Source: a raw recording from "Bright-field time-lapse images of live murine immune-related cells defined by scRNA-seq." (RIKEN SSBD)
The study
Single live mouse cells were filmed without labels, then isolated by an automated cell picker and profiled by single-cell RNA sequencing, which gave each cell its type. One set covers three cell lines (T cell, leukemia, hematopoietic progenitor), apparently imaged as a mixture (inferred from the file name); the other covers primary blood CD4+ T, CD8+ T and B cells.

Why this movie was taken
It is one of many recordings that pair a cell's bright-field appearance over time with its sequencing-defined type; it was not chosen for a particular event. This cell was assigned to the T cell line. No treatment, stimulus or control is recorded; medium, temperature and substrate are unknown. Greyscale transmitted light, Nikon Ti2-E, 20x objective, one focal plane; brightness is optical contrast and depends on focus, not a reporter. 30 frames, 1 min apart, 0 to 29 min. The field is a 32 x 32 µm crop, enlarged 4x to 0.08 µm per pixel, so fine detail is interpolated. The crop seems re-centred on the cell in each frame (inferred), so travel across the dish cannot be read. No frames were dropped or averaged.

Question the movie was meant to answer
What do the outline, size and internal texture of this cell look like over 29 min, and do they change?

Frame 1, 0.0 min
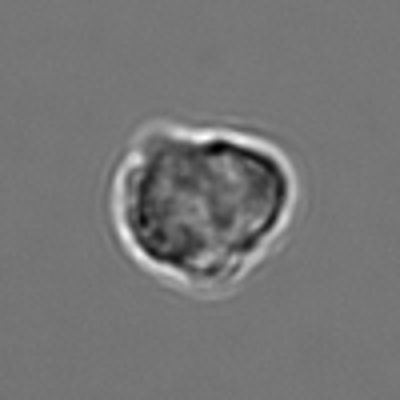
This is a single live mouse cell, assigned by its transcriptome to a T cell line. In general, proliferating T cell lines are lymphoblasts: a large nucleus fills most of the cell, wrapped in a thin cytoplasm holding mitochondria, ribosomes and vesicles. Beneath the membrane, an actomyosin cortex holds the cell under tension. Where the cortex weakens or detaches, cytoplasmic pressure can push out a bleb; where actin polymerises, the membrane advances as a lamella or pseudopod. With no label or recorded stimulus, the movie probes the cell's unprompted behaviour: whether its cortex and contents keep rearranging over half an hour.

At the start the cell looks intact and probably viable, with a sharp refractile boundary and a richly mottled interior. It spans roughly 15 by 13 µm to the outer edge of its bright rim, consistent with a growing blast rather than a small resting lymphocyte. Its cortex is not evenly rounded: one shoulder bulges into a pale, smooth, blunt protrusion, and the roughly opposite margin carries a second low-contrast bulge with small folds. Their paleness suggests thin, organelle-poor cytoplasm, as in blebs or short lamellae, though part of the edge lying out of focus could look similar. The dark granules near one flank may be organelles, but the nucleus cannot be outlined confidently. One frame cannot tell whether the protrusions are growing or retracting.

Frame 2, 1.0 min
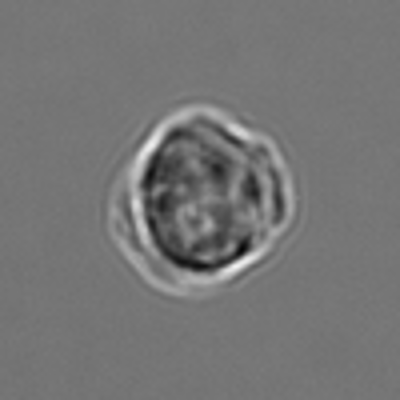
The cell rebuilt much of its edge within a minute, so its surface is active rather than held in the irregular shape of the first frame. The blunt shoulder protrusion is no longer recognisable, and that side now has a smoother, continuous contour. A thin, nearly granule-free crescent, about 2 µm deep, now skirts the lower-left flank outside the sharp edge of the cell body, and a broader cap with folded inner lines covers the opposite flank.

Blebs can inflate and retract on this timescale: pressure lifts membrane off the actomyosin cortex, typically for 10–30 s, then a new cortex forms and pulls it back over 1–2 min (PMC4632591). The inner lines could be old cortex beneath lifted membrane, but actin-driven veils or ruffles seen edge-on would look much the same. The mottled interior is also rearranged, so the cell may have rolled or shifted in focus, bringing existing protrusions into profile. One-minute sampling cannot separate these options. The dense, well-bounded body gives no sign of lysis.

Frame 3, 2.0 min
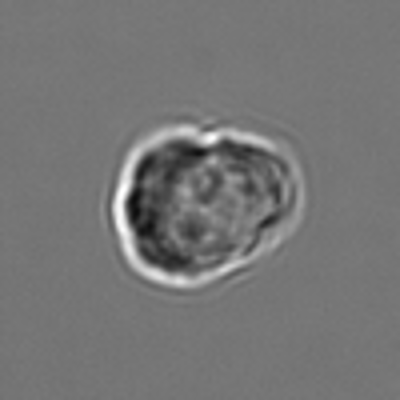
The cell has reshaped again, and its thin margin has shifted. The pale crescent along the lower-left flank is gone, and dense, granular contents now reach the sharp edge there. Cytoplasm may have flowed into a bleb or veil, or the cortex may have pulled it back; re-centring hides which boundary moved. The opposite cap persists as a narrower pale rim, with a dark fold where the body bends inward beneath it.

A new notch, about 1 µm deep, pinches the upper margin between two rounded lobes. It could be a local actomyosin contraction or the crease between neighbouring bulges. Nothing clearly matches it across the cell, so it does not suggest a cleavage furrow. The outline is now elongated, about 15 by 12–13 µm, but a roll could also cause this.

Dark granules line the flank away from the cap, around a paler centre with two darker patches. That centre might be the nucleus with nucleoli, but this is a guess without a stain.

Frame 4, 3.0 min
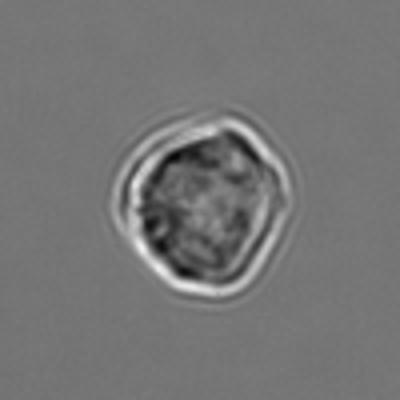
The cell has shifted its thin margin to new sites within a minute, consistent with a cortex that keeps giving way or advancing locally and then recovering. A smooth crescent, about 1.5 µm deep, now lies outside the sharp upper-left flank, where granular contents met the edge a minute ago. Its limited arc and abrupt lower end favour a shallow bleb or veil over the fringe of a defocused edge. On the opposite flank, the folded cap has become a smoother band between the outer membrane and a curved inner line, perhaps the old cortex or the edge of the cell body at another depth.

The notch has gone and a blunt corner projects near its former site, further evidence against a cleavage furrow. The outline is less elongated, about 14 µm each way including the crescent, but angular, so the cortex has not rounded up uniformly. The two dark central patches are no longer recognisable, weakening the nucleolus guess. A roll or focus shift could explain part of this.

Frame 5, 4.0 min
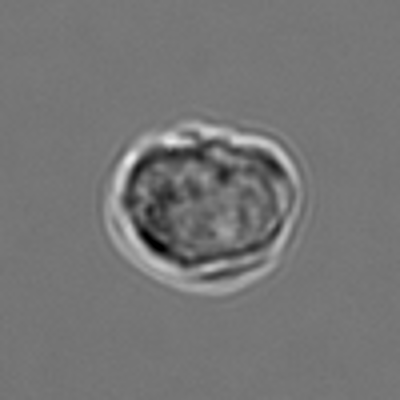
The cell has again moved its thin margin, now over the lower flank, and its dense body has become flatter and more elongated. A smooth layer, up to about 2 µm deep, now lies outside a nearly straight, angled body edge. Because this layer does not follow the body's shape, it is more likely a bleb or thin veil than a defocus fringe. The upper-left crescent has gone, and the band opposite it has shrunk to a short, narrow lens.

The upper margin has crumpled into folds of about 1 µm near the former corner. Retracting blebs wrinkle like this in other cells, but actin ruffles could too.

The overall outline is about 15 by 14 µm, so there is no clear swelling or shrinkage. Pressure and cortical tension are probably redistributing cytoplasm, although a roll could bring a different face into profile. A thin lower layer was also present at 1 min, but it need not be the same patch of membrane.

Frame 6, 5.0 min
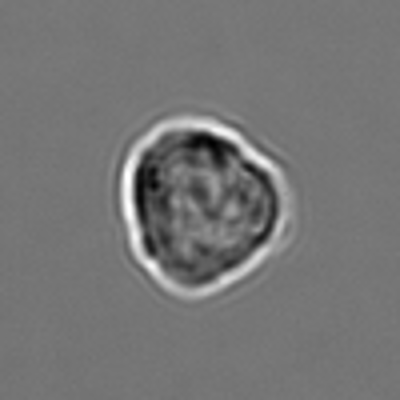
The cell has lost nearly all of its thin margin and is now bounded by one sharp edge, with granular contents pressed against it almost all the way round. The lower layer and the upper folds are both gone within a minute, leaving only a faint fringe, about 1 µm, on the right flank. The dense body looks somewhat broader while the overall outline is slightly smaller. This fits cytoplasm refilling the layer as a new cortex draws the membrane in, as in bleb recovery elsewhere, but a veil folding back or a roll could give the same view.

The cell has not relaxed into a sphere: it is a blunt triangle, about 15 by 13–14 µm, with a shallow dent in its upper-right flank, so cortical tension is probably uneven. Dark material is now concentrated beneath the upper margin and along the left flank, while the interior shows no clear nuclear boundary. The intact edge and the speed of the change argue against a dying, leaking cell.

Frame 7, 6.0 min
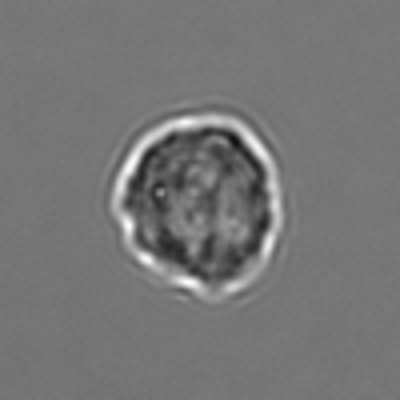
The cell has rounded over its upper half while its lower-left edge has buckled, so cortical tension is probably still uneven but distributed differently. The dent in the upper-right flank and the blunt right-hand corner have gone, leaving a continuous arc. The lower-left flank, smooth a minute ago, now carries shallow scallops, and a small point projects at the bottom. Local contraction could pucker the membrane like this, as could short actin ruffles or excess membrane left by a retracted protrusion. A roll could also bring a different face into profile.

The faint right-hand fringe is no longer distinct, and only a narrow pale pocket, under about 1 µm deep, separates granular contents from the lower-right edge. The outline remains about 15 by 14 µm, so the reshaping brings no clear change in size.

Inside, the dark material is more evenly spread around the periphery. A bright, dark-ringed spot near the left flank may be a lipid droplet or vesicle, perhaps one of the earlier dark granules at a different focus.

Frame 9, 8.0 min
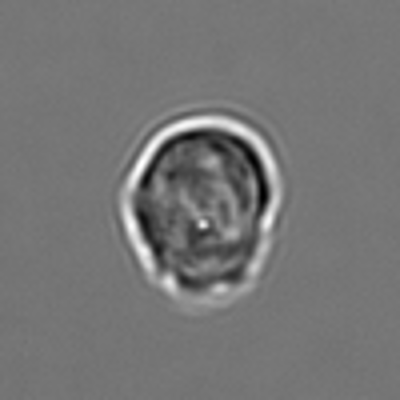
The cell has become elongated with two unlike ends, so its cortex is probably now under different tension or attachment at each end rather than puckered in scattered patches. At 7 min the lower-left scallops had smoothed, while a blunt lobe beside a shallow notch replaced the point at the bottom, and a small pale pocket lifted from the left flank. By 8 min that pocket had gone, the upper half had become a smooth dome, and the sides tapered to a folded lower end, with a pale layer about 1–1.5 µm deep beyond the folds. A bleb or thin veil would fit.

The outline is now about 16 by 13 µm, longer and slightly narrower, so this looks like reshaping rather than clear growth. Motile T cells polarise this way, but one frame without readable travel cannot show it, and a roll could mimic it.

A bright, dark-ringed spot, not visible at 7 min, now lies more centrally. It may be the earlier droplet or vesicle returning to focus, or a different one.

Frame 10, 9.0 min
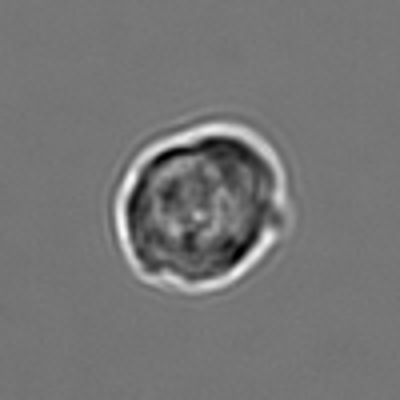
The cell has given up its two-ended shape within a minute and drawn into a lumpy body, but it has not become round: its long axis now lies obliquely, about 45° from its direction at 8 min. The folded lower end and its pale layer have gone, and granular contents now reach a sharp edge there. The outline is about 15 by 13 µm, only slightly shorter than before. The difference between the two ends was therefore brief, while some elongation remained; turning of the cell or redistribution of cortical tension could each have swung its axis. Losing the thin layer could account for the shortening without a loss of volume.

The cortex is still uneven: the upper dome has flattened into a shallow dent, a small pucker marks the lower-left margin, and a low-contrast nub, about 1 µm, interrupts the right edge. The nub could be a new small bleb, a ruffle, or a remnant of the withdrawn end if the cell turned or rolled.

The bright spot remains near the centre but is dimmer, so it is probably the same droplet or vesicle shifting slightly in depth.

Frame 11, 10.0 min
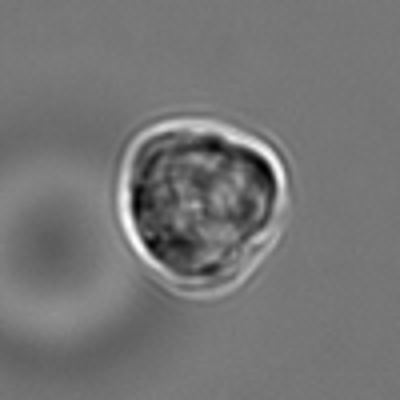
The cell has put out thin margin again, now along the lower-right flank and around the bottom, where granular contents met the edge a minute ago. The pale layer is about 1-2 µm deep and holds a slanting fold. It reaches the site of the right-hand nub, so the nub may have been its first part, though one-minute sampling cannot show it spreading. A broad bleb filling over an old cortex would fit, as would a ruffling actin veil.

Elsewhere, the lower-left pucker has smoothed. The upper-left shoulder has rounded out over a paler rim, leaving a shallow dent farther right. Tension has probably shifted around the cortex without clear growth: the outline is still about 14 µm across. The central bright spot persists, faintly, which makes a large roll less likely unless it lies near the rotation axis.

A defocused round object, perhaps another cell at a different depth, now lies nearby to the left. No contact is evident, and the new layer is mostly on the far side, so a response to it is unsupported.

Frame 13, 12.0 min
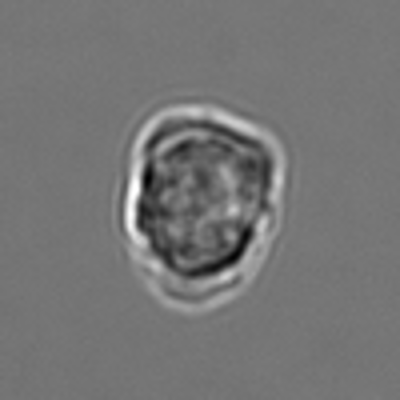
The cell has stretched out again and now carries thin margin at both ends, so the marked elongation of 8 min has recurred, now with both ends layered. At 11 min the lower layer was mostly a narrow rim around a ragged, lobed body edge, while a smooth, granule-poor cap about 2 µm deep had appeared under the upper-left margin. By 12 min the lower layer had deepened to about 2 µm between body edge and outer rim, with folds inside, and a curved line marked off a band across the top.

Cortical squeezing of the midregion could push fluid cytoplasm into blebs at both ends; the body's sides have straightened, and the outline is about 16–17 by 12–13 µm. The folds would also fit actin ruffles, and a roll could add length in profile. The curved line might be old cortex or the edge of the organelle-rich core.

The nearby object has left the field since 11 min while reshaping continues, further weakening any case for a contact response.

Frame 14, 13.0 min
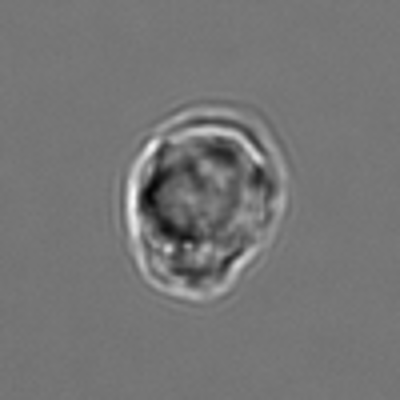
The cell's two thin ends have diverged: the lower one has filled with granular contents, while the upper one is now more clearly a thin cap. The lower folds and pale layer are gone, and organelle-rich cytoplasm reaches a sharp edge there. Cytoplasm flowing in as a new cortex drew the membrane back would fit, as would a veil folding in. The upper curved line persists as a bright, sharp edge beneath a smooth layer about 1-1.5 µm deep, which favours a real boundary of the cell body, perhaps with old cortex, over a passing internal texture.

The outline has shortened to about 15 by 12-13 µm, and the lower-right flank is pinched inward, probably by local contraction. Two or three bright spots, probably droplets or vesicles, now lie in the refilled end, but none can be matched securely to the earlier central spot. Above them, a smoother grey region about 7 µm across, bordered by a dark crescent, is a candidate nucleus. A roll or focus shift could have revealed both.

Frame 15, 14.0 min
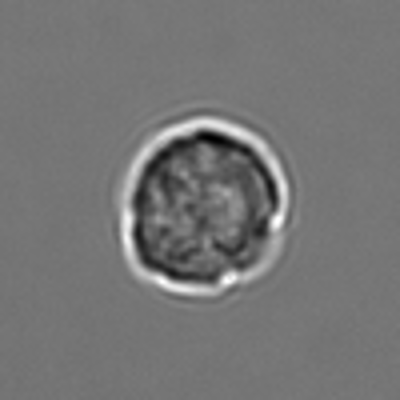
The cell has rounded up and resolved its upper cap, while a new shallow bulge has formed on the flank that was pinched inward a minute ago. Dense contents now reach a sharp edge over the top, as when a recovering cortex draws a bleb back, although a veil folding in would also fit. The outline is about 14 by 13 µm, so the cell has lost its elongation and thin margin without clear shrinkage.

At the lower right, a smooth, low-contrast arc about 6 µm wide bows out between two bright corners. These abrupt shoulders resemble the edges of a bleb, where membrane lifts from cortex that remains attached on either side. Strong local contraction can tear or detach the cortex, so the earlier pinch may have set up the bulge, but one-minute sampling cannot show that sequence.

The bright spots and candidate nucleus are no longer recognisable. The thicker, more even edge suggests a focus change or taller cell, and a roll remains possible, so the nuclear guess gains no support.

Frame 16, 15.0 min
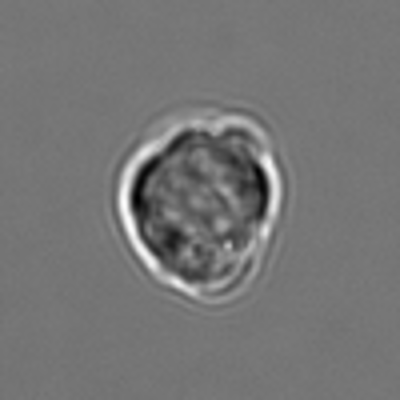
The cell's cortex has loosened at both ends again. The lower-right bulge has outlasted one interval and now shows two boundaries: a curved inner edge around granular contents and an outer membrane about 1 µm beyond it. That favours membrane lifted off old cortex, although a thin veil over the cell body would look similar. The layer now reaches around the bottom, past the lower bright corner of a minute ago, so the detachment may have spread, or a roll may have brought more of it into profile.

At the opposite end, the smooth arc has broken into lobes around a notch less than 1 µm deep, and a very faint fringe covers the upper-left shoulder. The right-hand lobe, about 4 µm wide, may be a new bleb. No matching notch opposes it, so division is unsupported. The outline is about 15 by 13 µm, elongated again without clear growth.

A small bright spot, probably a droplet or vesicle, has come into view near the lower layer, but it cannot be matched to the earlier ones.

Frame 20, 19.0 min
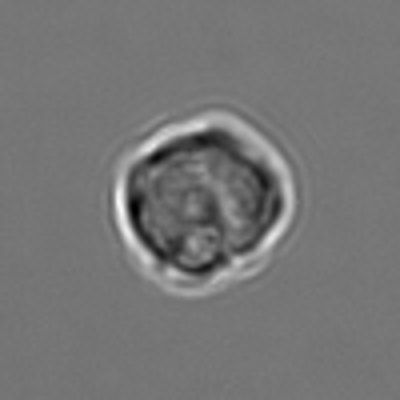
The cell let its margin expand at both ends, refolded the lower one and then drew it in again, ending broader with only shallow bulges there. By 16 min the lower-right layer had spread around the bottom, about 2 µm deep, outside a continuous body edge, while a shallower pale cap, about 1.3 µm deep, lay across the top. At 17 min nested curved folds replaced the lower edge and contents filled the top. Successive layers of old cortex in a bleb could look like this, as could actin ruffles. A small round bulge, about 2 µm wide, also appeared on the upper-left flank. Its narrow base makes it the most bleb-like protrusion so far; within a minute it was gone, consistent with rapid recovery. By 18 min dense contents refilled most of the lower end, with thin layers along both sides.

Now the outline is about 15 by 14 µm, without clear growth. A smooth grey interior crossed by a curved line, beside a rounded compartment about 3.5 µm wide, could be an indented nucleus beside a vacuole or organelle cluster, modestly reviving the nuclear guess. Surface folds above or below, or a roll, could mimic it, and no matching outer furrow suggests division.

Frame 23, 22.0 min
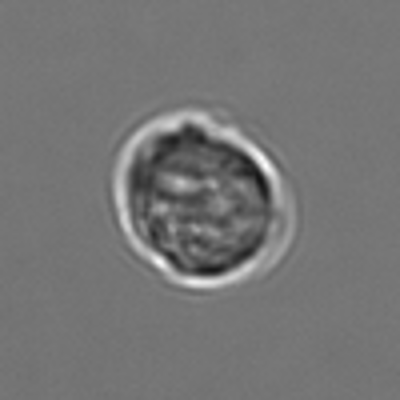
The cell kept moving its thin margin from place to place, and its upper end gave the best hint so far of contents entering a protrusion. By 20 min the lower bulges had drawn in to a sharp edge, while a dark plug, about 2 µm wide, poked from the cell body into a pale cap at the top. At 21 min granular material filled that end, as if organelle-rich cytoplasm had flowed through a gap in old cortex into a bleb. The coarse pattern of the interior partly carries over from 20 to 21 min after a turn of about 15°, which makes a large roll less likely, though a ruffle remains possible. A layer with an inner line had meanwhile reopened below, and by 22 min it too was gone.

Now the pointed upper end has gone, but the cell is not round: it is about 15 by 13 µm, stretched toward the lower right, where a smooth crescent about 1.4 µm deep has opened on the right flank. A small dark nub beneath the upper edge may be contents still being withdrawn. There is no clear growth.

The curved line and rounded compartment of 19 min vanished within a minute, so I withdraw the support they gave an indented nucleus; surface folds or a passing focal view are likelier.

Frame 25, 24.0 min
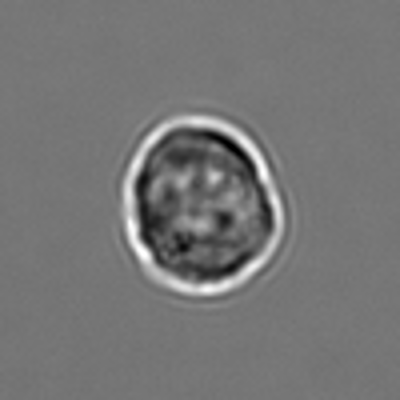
The cell opened one more thin protrusion and then closed it, ending with almost no free margin. By 23 min the right-hand crescent had gone and most of the body had become nearly circular, while a pale cap about 1.5 µm deep had lifted over the upper-left shoulder, extending to the site of the dark nub. The bright body edge stopped abruptly at both ends of the cap, as expected if membrane had detached over a limited arc and fluid, organelle-poor cytoplasm had entered beneath it; an actin veil could look similar.

By 24 min that cap had also been lost, and dense contents meet a sharp edge nearly all round, consistent with a rebuilt cortex. A pair of pale patches and neighbouring dark spots in the upper interior can be followed from 23 to 24 min with a turn of only about 10°, so a large roll probably did not hide the cap. The cell is now about 14 by 13 µm, with a blunt right-hand corner, so tension is probably still uneven. The slightly smaller outline fits loss of thin margin or a taller shape and does not demonstrate volume loss. Two dark spots, about 1 µm each, could be granules or nucleoli; no nuclear boundary decides between them.

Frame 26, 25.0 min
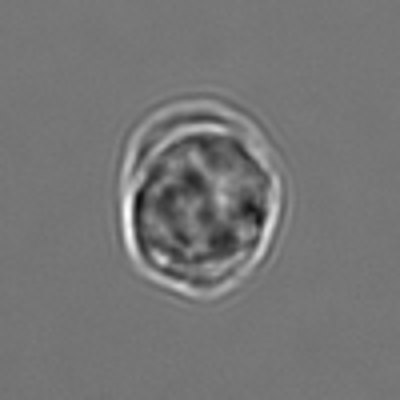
The cell has reopened its thin margin at both ends within a minute, so the nearly complete sharp edge at 24 min was a brief recovery rather than a settled cortex. A smooth cap, about 2 µm deep, now arches over the top and upper-left shoulder, overlapping the site of the 23 min cap. That cortex may have stayed weak after rebuilding, although a roll could return the same face to profile. Beneath the cap, the bright body edge stops abruptly toward the upper right, where a gap in old cortex or a change in depth is possible.

At the bottom, a curved inner line separates the granular core from a layer about 1–1.5 µm deep. Contraction around the compact core, squeezing fluid cytoplasm into both ends, would fit; actin veils remain an alternative. The outline has lengthened to about 15–16 µm at nearly unchanged width, and its projected area is about 13% larger, without showing growth. The edge away from the thin margin has lost about a third of its contrast, so the whole cell has probably flattened or shifted in depth, rather than changing only at the cap. Several dark patches now scatter through the interior, and the earlier pair cannot be traced among them, so the nucleolus reading gains no support.

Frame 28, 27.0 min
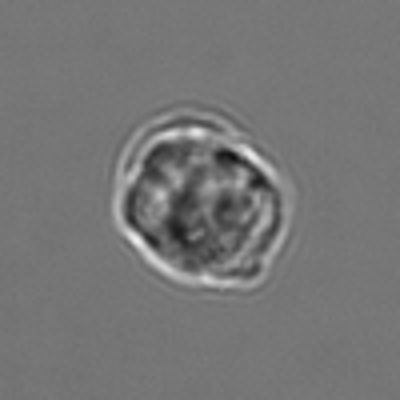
The cell closed its upper cap and then reopened it, so the upper-left margin has now opened repeatedly, possibly over a weak patch of cortex. By 26 min dense contents met a thick, sharp edge over the top, now dented into shallow lobes; only a small pale pocket remained at the lower right. By 27 min a smooth cap, about 1.5 µm deep, again covers the upper-left shoulder, overlapping the 23 and 25 min sites. Cycles of membrane detachment and cortical repair would fit, but alternation at the sampling interval cannot establish a true rhythm. The contrast of the rest of the edge rose at 26 min and fell again at 27 min, so flattening and rounding of the whole cell, rocking or focus shifts could also reveal and hide the cap.

At the opposite end, the pocket has become a layer about 1.5–2 µm deep outside a curved inner line, with a small folded nub beside a notch. Cortical squeezing may be pushing fluid cytoplasm to both ends, although the folds also suit actin ruffles. The outline is about 15 by 12.5–13 µm along this axis, stretched without clear growth. The mottled interior still reveals no secure nuclear boundary.

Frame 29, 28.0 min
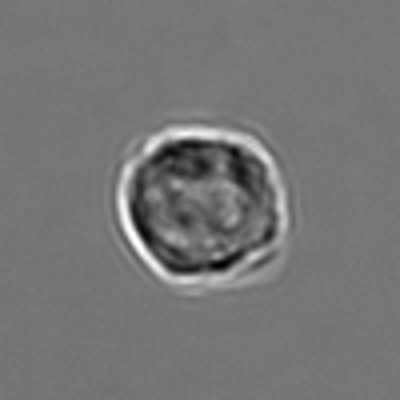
The cell has drawn its upper cap back in again, so the upper-left site has now opened at 23, 25 and 27 min and closed at 24, 26 and 28 min. Each opening seen here lasted less than 2 min. That fits a weak patch of cortex that detaches and recovers quickly: blebs in other cells typically expand for 10–30 s and retract over 1–2 min (PMC4632591). Faster cycles would look the same at this sampling. Each closure also brings a thicker, brighter edge: the cell may be rounding up taller, or rocking or a focus shift may hide the cap.

A small step in that shoulder may be the last trace of the cap's margin. At the lower right, the folded nub has gone and the layer has shrunk to a short pocket, about 1–1.5 µm deep, so recovery there is incomplete. The outline is about 13–14 µm across, as expected after losing thin margin, without demonstrating volume loss.

Dark material now rims a smoother grey centre containing one dark spot, possibly a nucleus and nucleolus, but still without a secure boundary.

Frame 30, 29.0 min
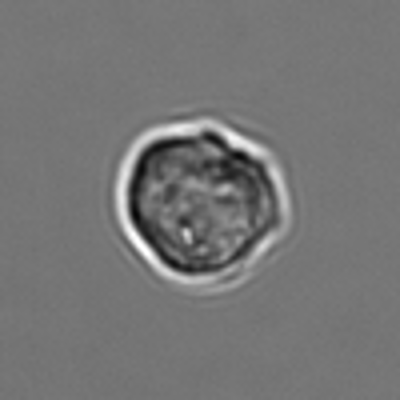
The cell has not reopened its upper-left cap, so the open-and-close alternation since 23 min has broken. The cortex there is probably holding for now: the small step has smoothed into a continuous edge with dense contents against it. The weak or contracted region seems to have moved to the upper-right flank, smoothly curved a minute ago. It now has a low peak and an angled, stepped edge, with dark material just beneath. Local contraction or a retracting bleb or ruffle would fit, as would a roll that turned the old site out of profile.

The lower-right pocket has shrunk to a sliver under 1 µm deep nearer the bottom, so recovery there is nearly complete. The outline is about 14 µm across, so half an hour of reshaping ends without clear growth, division or lysis.

The dark spot I suggested might be a nucleolus now adjoins a bright streak, which favours a refractile granule or droplet; the nucleus remains unidentified.

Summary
This cell, assigned to a T cell line, kept a dense, organelle-rich body while its margin was rebuilt from minute to minute. In blebbing cells generally, actomyosin tension pressurises the cytoplasm, membrane lifts where cortex weakens, and new cortex then draws it back, with expansion over 10–30 s and retraction over 1–2 min (PMC4632591). That may explain many of the smooth, granule-poor caps and layers, about 1–2 µm deep, that came and went here, although actin veils, flattening, rolling or focus shifts could explain some of them. Two other cells of this line also changed their margins from minute to minute, so this activity is not peculiar to one cell.

Thin margin at 0–4 min was almost gone by 5 min. The cell stretched at 8 min, stayed somewhat elongated along a new axis at 9 min, and stretched again at 12 min, when it was 16–17 µm long with thin margin at both ends; it rounded up by 14 min. The lower end reopened and refolded at 15–18 min, with a cap at the top as well at 16 min, and contents appeared to enter an upper protrusion at 20–21 min. An upper-left cap was present at 23, 25 and 27 min and absent at 24, 26, 28 and 29 min. The cell ended compact, about 14 µm across, with a stepped upper-right edge and a sliver of thin margin below.

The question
The movie answers this partly. The outline clearly changes: it is irregular at 0 min, a blunt triangle at 5, elongated with layered ends at 12, oval with a side crescent at 22, nearly round beneath a cap at 23, and compact but angular at 29. Length to the outer rim varies reversibly between about 14 and 17 µm, and projected area varies by about 4% around its mean without a clear trend; volume cannot be measured from one plane. When projected area is larger, edge contrast is usually lower, even away from the thin margin, as if the whole cell alternately flattens and rounds up, although focus could contribute. The interior stays mottled and dense, but its granules, bright spots and smooth patches mostly rearrange too fast to trace at one-minute sampling; the best matches, at 20–21 and 23–24 min, need turns of only about 10–15°. No nucleus is secure. Rolling and focus are therefore not generally separated from true internal movement. No division or lysis is visible.

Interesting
1. The upper-left cap returned at three alternate frames (23, 25, 27 min), each opening seen lasting less than 2 min. This could mark a persistently weak patch of cortex. Confidence is low: the interior pattern persisted through the first closure, which argues against a large roll there, but the whole edge dimmed at 25 and 27 min, so flattening or a focus change could have exposed the cap. Imaging every 1–2 s in several planes with membrane and F-actin labels would test it, with myosin inhibition predicted to suppress blebs.

2. Thin margin often appeared at opposite ends as the body lengthened (12, 25, 27 min). Contraction around the middle may squeeze cytoplasm both ways, perhaps an unstable attempt at polarity. Confidence is moderate for the shape and low for the cause. Labelled myosin, 3D imaging and uncropped tracking would show whether contraction precedes lengthening and whether the cell travels.

3. A dark plug entered a pale cap at 20 min, and granules filled that end at 21 min. Organelles may pass through a gap in old cortex. Confidence is low; fast two-colour imaging of F-actin and mitochondria could reveal such a gap.

